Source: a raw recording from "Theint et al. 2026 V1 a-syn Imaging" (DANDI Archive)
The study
The authors inject primary visual cortex (V1) of Thy1-jRGECO1a mice with alpha-synuclein pre-formed fibrils, which seed aggregates, or a control solution, and image the awake mice through a cranial window over the following months, as a model of Lewy body dementia.

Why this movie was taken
It is one of many recordings of spontaneous or visually evoked activity, not chosen for what it shows. Awake head-fixed mouse 123, upper layers of V1, 4 months after injection; fibril or control is not stated. Two-photon imaging of the red calcium indicator jRGECO1a, brighter when neurons and their processes fire; it does not report aggregates. Left: fluorescence. Right: dF/F of the same field against each pixel's 30th percentile in the clip, black 0% to white +66%; faint flickering grain is photon noise. By protocol, gratings drifting in one of 8 directions were shown to the opposite eye for 1 s, with 3 s of gray between; onsets and directions are not in the file. A 0-59.6 s excerpt, 150 frames 0.4 s apart, each averaging 4 raw frames; rigidly aligned and smoothed, motion in depth remains. Pixels 1.1 µm; view may be rotated or mirrored.

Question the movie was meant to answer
What activity do V1 neurons show while the mouse views drifting gratings, where and when?

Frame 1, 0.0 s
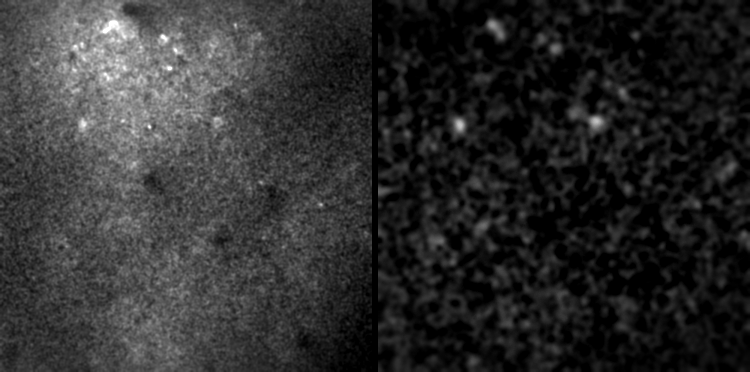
The tissue is the upper layers of V1 in an awake mouse, where excitatory pyramidal neurons receive input relayed from the eye through thalamus and layer 4, along with input from one another. Thy1 drives jRGECO1a mainly in such neurons. When a cell spikes, calcium enters through voltage-gated channels and the indicator brightens, then dims over several hundred milliseconds as calcium is cleared. In healthy mouse V1, many of these cells prefer particular grating orientations or directions, and local inhibition keeps firing sparse. The recording tests which cells fire, and whether alone or together; seeded alpha-synuclein might alter that, but this mouse's treatment is unknown.

At this moment only a few cells are active. Two compact, roughly soma-sized spots stand well above their own baselines and match bright spots in the fluorescence, so they are probably cell bodies with recent spikes. A fainter patch beside one of them and weaker spots nearer the brightly labelled region may be other somata or dendrites. Most of the neuropil is quiet. Many of the brightest small puncta show little dF/F and are probably stable deposits, such as indicator in lysosomes; the dark gaps are probably vessels. One frame cannot show whether a grating drove this firing.

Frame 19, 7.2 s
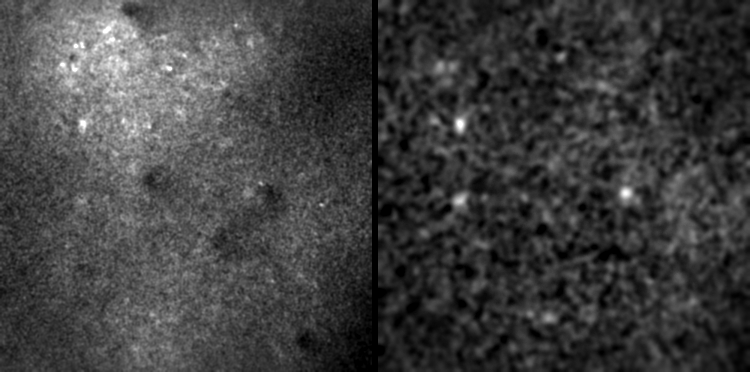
Firing passes between individual neurons rather than recruiting the whole field. The left-hand cell active at the start dims within about a second, bursts again from 3.6 to 4.4 s, is nearly back to baseline by 4.8 s, and is bright once more now. These repeated rises and falls fit separate short spike bursts, each followed by calcium clearance. The other strong starting cell has stayed quiet, while a different neuron, low and to the right, flashed once near 2.4 s, and one just outside the brightly labelled region was active at 5.2–5.6 s. Two more cells are now active, one below the repeating cell and one beside a dark, probably vascular gap.

The repeats, about 3.6 s apart, are close to the 4 s stimulus cycle, as a grating-driven cell would show. Two intervals without known onsets are too few to exclude spontaneous bursts.

The neuropil flickers rather than rising steadily: it is up at 6.0 s, lower again by 6.8 s and highest now. Shared dendritic and axonal input could do this as arousal or visual drive rises; fine structure also changes slightly more than usual in this last step, so a small depth shift may contribute.

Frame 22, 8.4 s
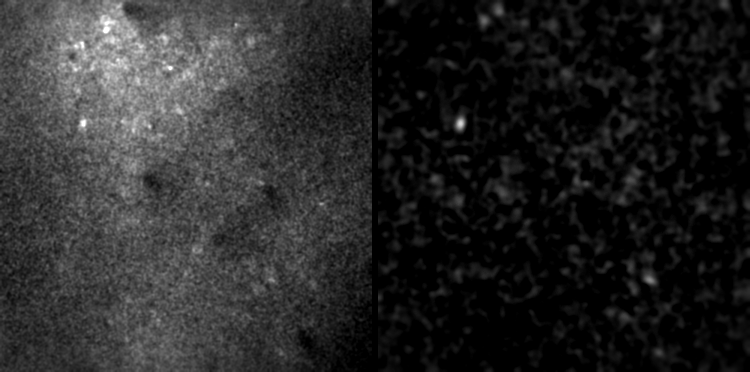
A small group of neurons fires in overlapping bursts, then most of the signal drops out at once. From 7.2 to 8.0 s the repeating left-hand cell brightens further, the cell below it stays active, and another neuron in the brightly labelled region joins by 7.6 s. The cell beside the vascular gap is already fading, so these neurons share a time window but not a single onset. Shared visual or local input could explain the overlap.

By 8.4 s diffuse fluorescence has fallen by about 10% across the whole field and only the left-hand cell remains strong, with a weaker one low and to the right. This is probably mostly a real fall in neuropil calcium: the vessel gap keeps its size and fixed structure elsewhere is as similar across this step as across any other, although it alters beside the upper vessel, so a small local shift is possible. In other Thy1-jRGECO1a mice, under anaesthesia, the signal halves within 110–180 ms once firing stops (PMC6181368), fast enough for this drop. The left-hand cell's persistence shows its own spiking outlasting that of its neighbours and the neuropil.

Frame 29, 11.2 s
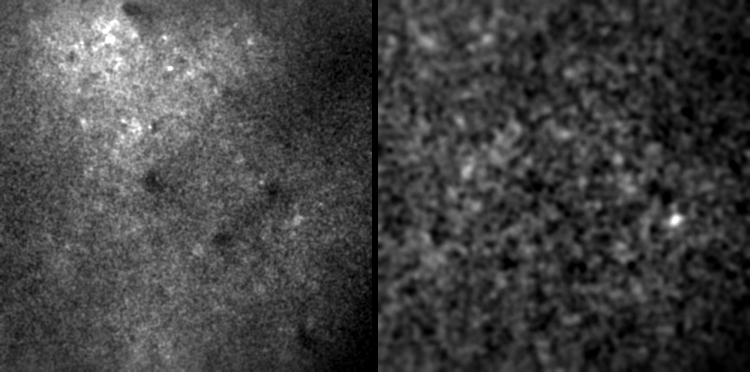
The repeating left-hand neuron ends its burst, the local network goes nearly silent, and then a different neuron fires against a broad neuropil rise. The left-hand cell dims from 8.4 to 8.8 s and is nearly at baseline by 9.2 s, a pace that fits dwindling spiking followed by calcium clearance. Apart from a faint diffuse rise at 9.6–10.0 s, little stands out through 10.4 s.

By 11.2 s one probable soma near the right-hand vascular gap is bright, with nothing comparable there at 10.8 s, so it probably spiked within the last few hundred milliseconds. The neuropil brightens by about 10–15% everywhere in the same step while fixed structures stay as they were, as shared axonal and dendritic input would do. In other work on mouse V1, neuropil responds to drifting gratings and fluctuates together over at least 200 µm (PMC5519560).

The left-hand cell shows no strong burst about 3.6–4 s after its last onset. An orientation- or direction-selective cell would skip gratings it does not prefer, so this does not exclude visual drive; it argues only against a burst in every cycle.

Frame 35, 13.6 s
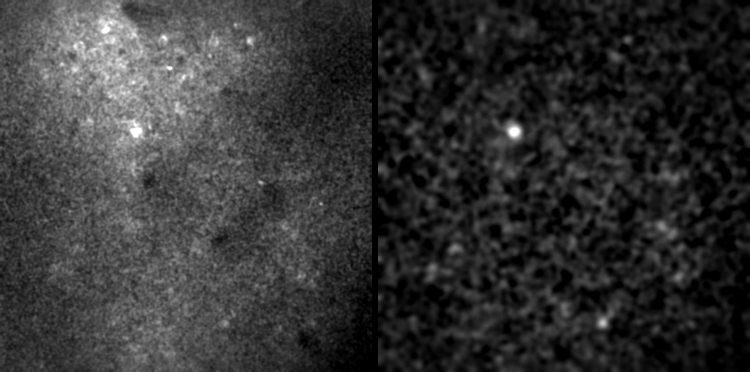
A small group of neurons fires within about half a second as the diffuse neuropil signal subsides, and one cell then outlasts the rest. The neuron near the right-hand vascular gap fades by 11.6 s while the neuropil stays bright. By 12.0 s that background has begun to drop and several weaker spots appear, among them the left-hand cell, weakly, about one stimulus cycle after its last burst began.

At 12.4 s a neuron at the lower edge of the brightly labelled region brightens, along with a probable soma close to, but distinct from, the earlier right-hand cell. More cells join at 12.8 s. The right-hand one peaks then and has nearly cleared by 13.6 s, as after a brief burst, whereas the first holds its level through 13.6 s, probably because its spiking lasts longer. Such different courses fit separate firing, not one tissue shift.

The clustered onset fits shared visual or local input, with cells differing in drive or tuning, but a spontaneous event remains possible.

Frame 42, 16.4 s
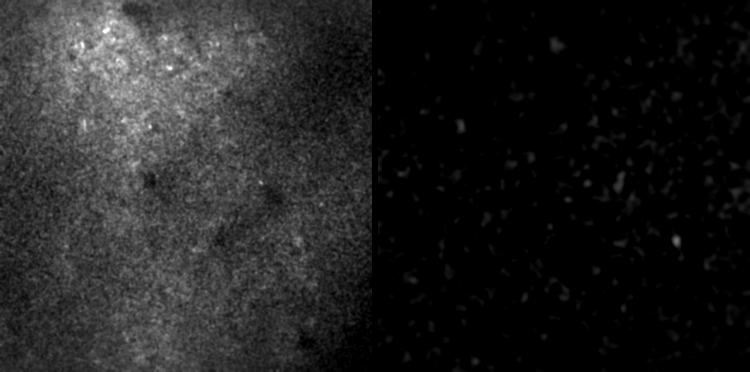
The sustained neuron at the edge of the brightly labelled region ends its burst, and firing passes to other cells. Its signal weakens by 14.0 s and lingers until about 15.2 s, so a few further spikes probably follow the main burst. At 14.4 s a neuron well below it flashes strongly, with nothing there at 14.0 s and little left by 15.2 s, so it probably fired one short burst. Another cell at the right side of the labelled region brightens with it. The field is nearly silent by 15.6 s.

At 16.0 s several probable somata and the neuropil brighten together, as shared input could cause; the left-hand cell joins weakly. By 16.4 s diffuse fluorescence has fallen about 16% everywhere, yet the vessels and labelled structures look the same, so the plane has probably not shifted. A rapid shared loss of neuropil calcium is the likelier reading. Two cells, to the left and right, still glow weakly, supporting real firing there.

The 16.0 s event follows the 12.4 s cluster by about one stimulus cycle, but the 14.4 s flash falls between them, so not all firing keeps one phase and visual drive cannot be judged from this group alone.

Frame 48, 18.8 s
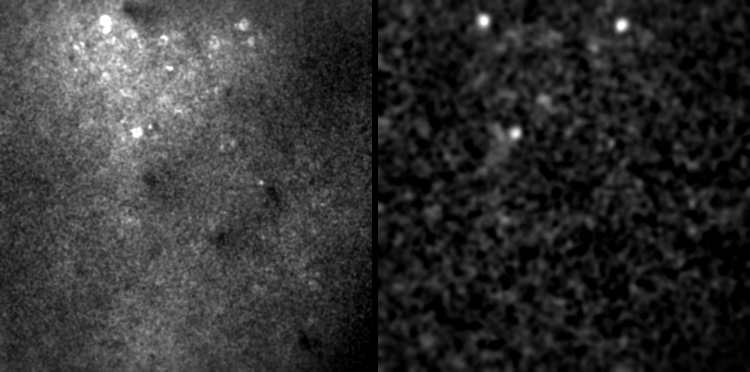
After more than half a second of near silence, neurons fire in staggered succession, with each cell keeping its own time course. From 16.4 to 17.2 s most of the field stays at or below baseline, with vessels and labelled cells still in place, so this is probably a genuine lull; neuropil signal returns abruptly at 17.6 s.

At 17.6 s a neuron within the brightly labelled region flashes, then largely fades by 18.0 s. The neuron near the right-hand vascular gap that fired at 11.2 s is active again, distinct from the one glowing at 16.4 s; it lasts until 18.0 s and is gone by 18.4 s. The neuron at the region's lower edge, at the same site as the sustained cell from 12.4 s, instead builds to 18.0–18.4 s and is a little dimmer at 18.8 s. An upper cell brightens from 18.0 s, and another to its right joins only at 18.8 s. With the background fairly steady after 17.6 s, these different courses indicate real, separate firing.

This group begins only 1.6 s after the 16.0 s event, so grating onsets 4 s apart cannot trigger both at one latency; different response delays, responses to grating offset, or spontaneous firing probably contribute.

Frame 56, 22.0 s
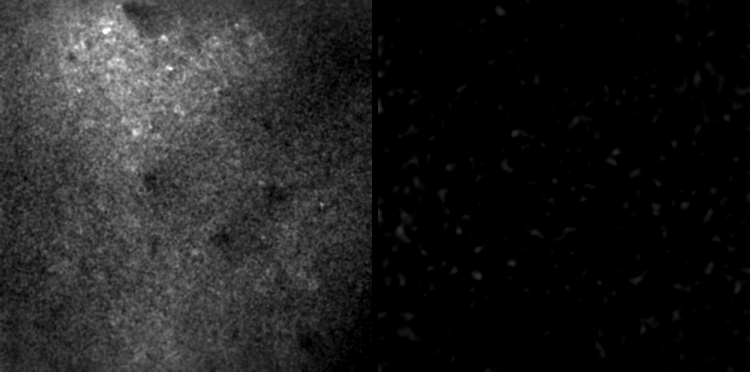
Firing keeps moving between small, changing sets of neurons, with little sign of field-wide recruitment. The two upper cells vanish between 18.8 and 19.2 s. Labelled structures around them do not change, and this indicator clears fast enough in other Thy1-jRGECO1a mice (half-decay 110–180 ms under anaesthesia, PMC6181368), so the end of a short burst explains it. The neuron at the lower edge of the labelled region stays strong at 19.2 s, fades by 20.0 s and glows again at 20.8–21.2 s.

At 20.0 s the repeating left-hand cell fires again together with the cell below it, the same pair that was active at 7.2–8.0 s. Its onset falls 12–13 s after that burst, about three stimulus cycles, so a preferred grating returning is a good candidate, though spontaneous co-firing of connected neighbours could also pair them.

Diffuse signal rises on the right at 20.4 s, then two probable somata stand out there at 20.8 s, perhaps because shared local input brought these neighbours to spike. By 21.6 s separate cells beside the upper vessel, on the right and at lower left are active. At 22.0 s diffuse signal falls about 11% across the field with structures unchanged, probably a real dip in neuropil calcium as at 16.4 s.

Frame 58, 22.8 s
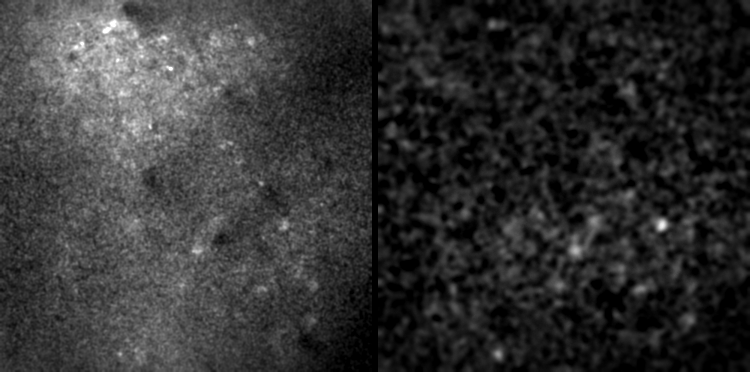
A right-hand neuron builds a burst as the neuropil recovers from its dip. The neuropil signal rises by about 10% across the field by 22.4 s, with vessels and labelled structures unchanged through fall and recovery, as a brief shared pause in axonal and dendritic activity would produce. The right-hand soma, already active at 21.6 s, is moderately bright at 22.4 s and brighter and compact in the same place at 22.8 s. Such growth fits calcium accumulating over successive spikes.

By 22.8 s a second probable soma glows beside the central vascular gap, as does one near the lower edge, with weaker spots at lower right. A thin streak runs close to the cell at the gap. It could be a dendrite carrying calcium, since the surrounding structures stay as they were, but one frame of a faint line cannot settle that. The activity is again a sparse, scattered set of cells, and this group alone does not tie it to a grating.

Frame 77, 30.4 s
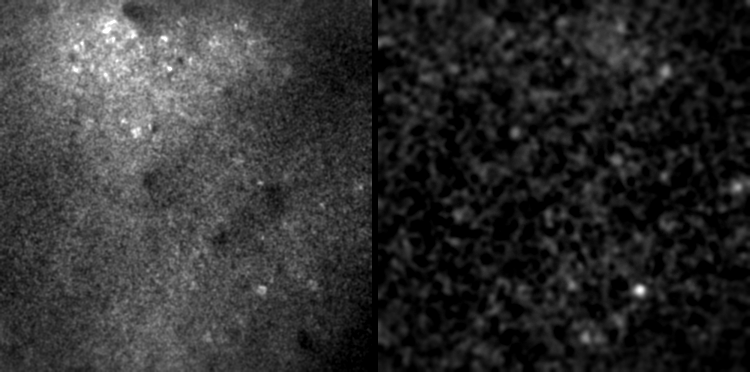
Several neurons fire again while others take single turns, so activity circulates through a sparse set of cells. A neuron by the central vascular gap peaks at 23.2 s. The left-hand cell then bursts strongly from 23.6 to 24.4 s and is near baseline by 25.2 s. This onset follows its 20.0 s response by 3.6 s and its bursts at 3.6 and 7.2 s by 20 and 16.4 s, all close to multiples of the 4 s stimulus cycle. Such regular returns, with whole cycles skipped, are what a cell tuned to a few grating directions would show.

The neuron at the lower edge of the labelled region is active from 24.8 to 26.4 s and again from 28.4 to 29.6 s, faint by 30.4 s; structures around it are steady, so these are probably two bursts rather than one interrupted by movement. The low right-hand neuron that flashed at 2.4 s fires again at 26.0–26.8 s.

At 29.2 s the right-hand soma seen at 22.8 s returns together with a lower-right neuron that glowed weakly then, so shared input could pair them. By 30.4 s the first has vanished while its partner stays bright, probably because its spiking continues. Not every cell keeps the 4 s spacing: this pair recurs after 6.4 s.

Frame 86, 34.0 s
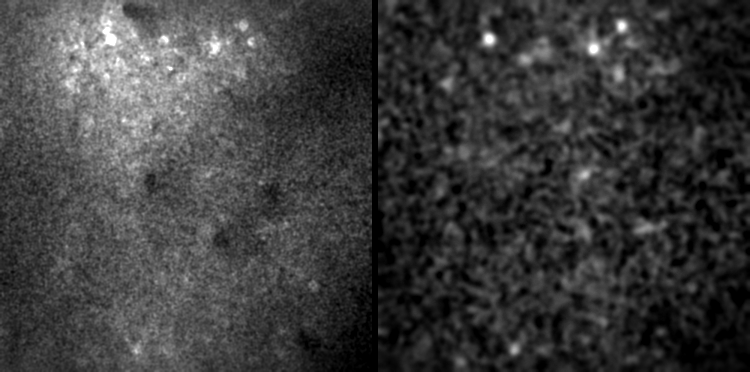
Two adjacent neurons beside the upper vessel fire in quick succession, then other cells take turns. The upper of the pair is bright at 31.6 s and its neighbour joins by 32.0 s. Both drop out by 32.8 s and return weakly at 33.6 s; at 34.0 s only the lower one is strong. Local or shared input could bring such neighbours to spike close together, but their separation at 34.0 s suggests separate bursts.

The sustained lower-right neuron, active since 29.2 s, is still strong at 31.2 s and gone at 31.6 s. Labelled structures around it do not change, and calcium signals in Thy1-jRGECO1a neurons can halve in 110–180 ms (anaesthetised mice, PMC6181368), so its spiking probably just stopped. A cell near the central vascular gap peaks at 32.8 s and leaves a weaker signal through 34.0 s, longer than clearance of one burst should need, so it probably fires a few further spikes.

At 34.0 s two further upper neurons appear as the neuropil brightens by about 6%, which shared input could explain; the fixed structures look the same, so a depth shift is less likely.

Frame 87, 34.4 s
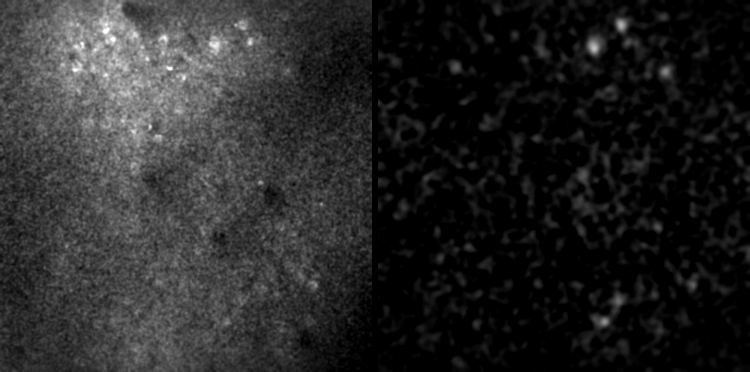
The two upper neurons that appeared at 34.0 s still stand out at 34.4 s, though dimmer, while diffuse neuropil signal falls about 11% across the field. Their survival of this field-wide drop strengthens the case that they really fired, because a general brightening would have faded with the background. Their dimming fits calcium clearance as spiking slows.

The strong neuron beside the upper vessel disappears within the same 0.4 s. Structures in the labelled region match across this step as closely as anywhere in the recording, so the plane has probably not moved. The cell's burst therefore probably ended, since this indicator can clear most of its signal in that time.

A cell farther right now glows moderately, with weaker spots near the lower edge; these are probably newly firing neurons. The neighbours thus end their bursts at different times, within one shared fall of neuropil input. This brief change alone gives no evidence for or against a grating response.

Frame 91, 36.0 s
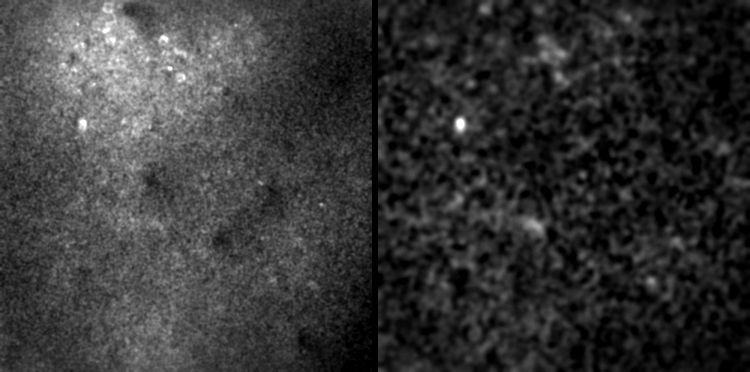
The repeating left-hand neuron, at the left edge of the brightly labelled region, starts another strong burst while most of its neighbours are silent. The two upper cells and the neuropil fall to or below baseline by 34.8 s and stay low at 35.2 s, with vessels and labelled structures unchanged, so this is probably a true lull in shared input.

At 35.6 s the left-hand cell is compact and bright in both fluorescence and dF/F, and it stays strong at 36.0 s. The puncta look much as they did at 34.8 s, when this cell was absent, and the surrounding neuropil is still weak, so its onset is real firing. It comes 12 s after its burst at 23.6 s and close to 16 s after the one at 20.0 s. With earlier onsets at 3.6 and 7.2 s, the cell keeps returning near multiples of the 4 s stimulus cycle, which makes visual drive its most likely cause even though grating onsets are not recorded.

The neuropil then rises by about 10% across the field at 36.0 s, with fainter patches among the labelled cells and near the central vascular gap, as shared input could cause. The burst begins before this rise, which argues against one synchronous onset.

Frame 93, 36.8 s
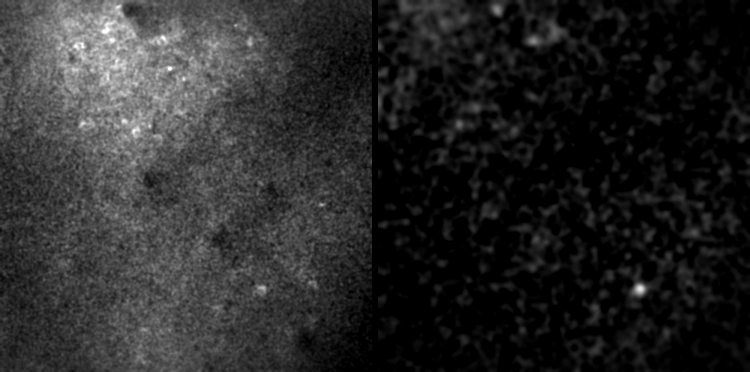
The left-hand neuron's burst gives way to firing in a lower-right cell, so activity again moves between scattered neurons. The left-hand cell is strong at 36.0 s, falls to about two-thirds of that at 36.4 s and to a weak trace at 36.8 s. This is slower than a single clearance step for this indicator, so its spiking probably dwindles rather than stopping at once, while the neuropil falls across the field.

The lower-right neuron is undetectable at 36.4 s, then compact and bright in both fluorescence and dF/F at 36.8 s. It occupies the site of the neuron that fired throughout 29.2–31.2 s, so the same cell is probably bursting again about 7.6 s after that episode began. The low surrounding neuropil rules out a general brightening, and structures around the cell do not change, so recent spikes explain it better than a soma drifting into view. Weaker spots beside the upper vessel may be other cells beginning to fire. The cell's recurrence is near two stimulus cycles, but two episodes are too few to call it visual drive.

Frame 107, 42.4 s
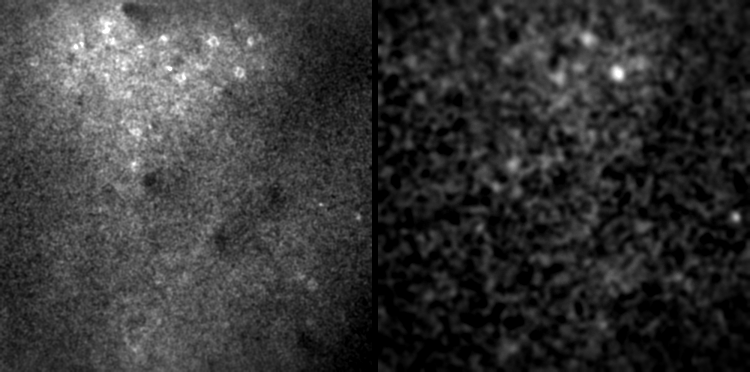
Firing keeps passing among scattered neurons, and the left-hand pair fires together again. The lower-right neuron is gone by 37.6 s, when the field is nearly silent, and one left-edge cell is active at 38.8 s. The cell below the repeating left-hand neuron then brightens at 39.2 s, and at 39.6–40.0 s both are strong, as at 7.2–8.0 and 20.0 s. The left-hand cell's onset comes 4 s after its 35.6 s burst and 16 s after the one at 23.6 s. It has now shown three sets of two bursts, each set about 16 s after the last. That is what an orientation-selective neuron would do if the 8 directions are shown in a fixed order, because opposite directions share an orientation and then fall 16 s apart; the order itself is not known.

At 40.4 s one other left-edge cell stands out while diffuse signal drops about 10% with fixed structure unchanged, so it probably fired during a real neuropil lull. At 41.6 s different neurons are bright at left and lower right, and the neuropil has recovered. By 42.4 s one upper neuron dominates, with weaker neighbours. In fluorescence these are rings, as expected of somata whose indicator fills the cytoplasm but spares the nucleus. Shared input probably recruits them.

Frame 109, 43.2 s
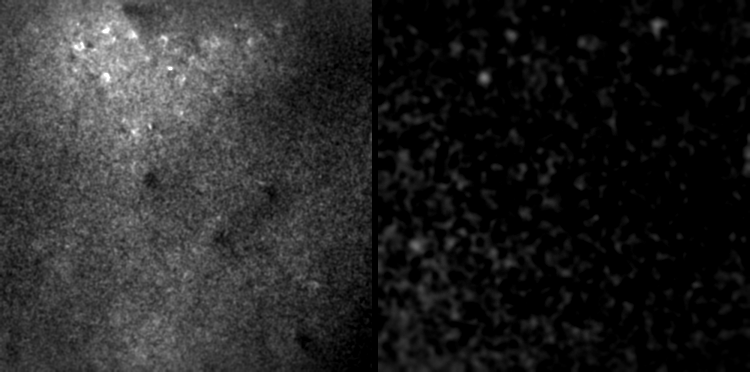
The neuron at the lower edge of the labelled region fires a short burst as the upper cells wane, before the neuropil goes quiet. The dominant upper cell falls to a faint trace by 42.8 s, as expected once its spiking stops, since fixed structures around it do not change. One weaker neighbour persists, and a separate soma just below the dominant cell brightens.

The lower-edge neuron, at the site that fired repeatedly earlier, becomes the strongest at 42.8 s. A ring-shaped soma already lay there at 42.4 s with little dF/F, and the neuropil dims as it brightens, so recent spikes explain it better than a cell drifting into view.

By 43.2 s its signal is gone, as after a brief burst. Diffuse fluorescence has dropped up to 10% in the upper part of the field but hardly at all toward the lower left. Such a graded fall with structures in place fits a regional loss of neuropil input. A left-hand soma and a few weaker spots still stand out and are probably firing. The staggered peaks weaken the case for one synchronous upper-cell event.

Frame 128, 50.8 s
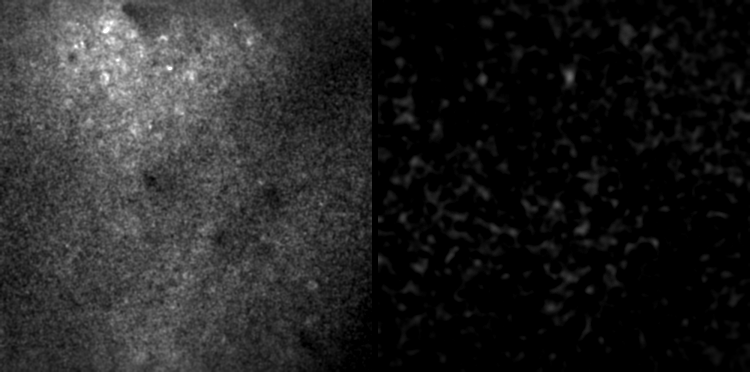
The network stays sparse: a few neurons take brief turns, and one broad neuropil rise recruits no obvious somata. At 43.6 s a neuron near the lower border flashes strongly and fades through 44.0 s. By 44.8–45.6 s two probable somata are active, one high on the right and one inside the labelled region, where a bright cell also appears in fluorescence. Two cells in the lower right are active together at 46.8 s.

At 47.2 s the neuropil is diffusely brighter, most on the left, yet no cell dominates. Shared subthreshold or axonal input could do this. By 48.4 s that signal has dropped and scattered somata glow among the upper cells, on the right and near the lower border, so the broad rise and the somatic firing do not peak together. A cell beside the upper vessel is strongest at 48.8 s.

Almost everything is below baseline at 49.6 s with structures unchanged, probably another lull in neuropil input. After brief partial recovery at 50.0 s and a renewed fall, one compact cell stands out at 50.8 s, close to but probably distinct from the one active at 45.6 s. This group alone ties no firing to a grating.

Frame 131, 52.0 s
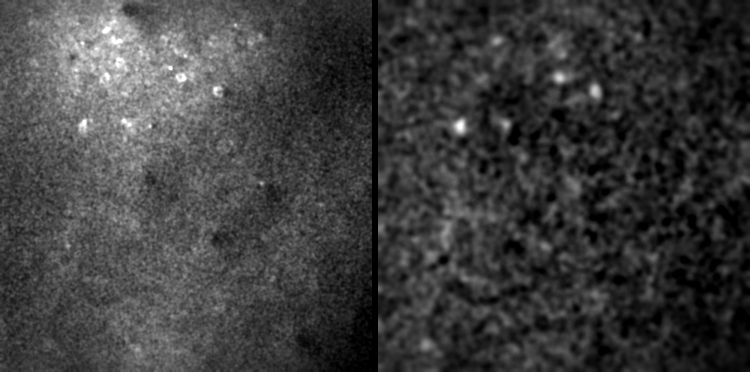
Four scattered neurons become bright together after about a second of low signal, led by the repeating left-hand cell. The weak cell present at 50.8 s is lost by 51.2 s as the whole field sinks to or below baseline, so its burst probably ended. Little recovers at 51.6 s, apart from faint neuropil on the left.

By 52.0 s diffuse signal rises by about 14% everywhere and four somata exceed it: the left-hand cell most strongly, a weaker neighbour, and two ring-shaped cells to the right, one at the site inside the labelled region active at 45.6 s. Vessels and other labelled structures keep their arrangement, so shared input explains the group better than a shift of the plane.

For the left-hand cell that input is probably visual. This onset falls 16.4 s after its burst at 35.6 s, which itself came about 16 s after those at 20.0 and, earlier, 3.6 s. Such spacing fits an orientation-tuned neuron meeting its preferred orientation again after four gratings, if the directions come in a fixed order. Whether the other three cells answer the same grating cannot be told from one joint event.

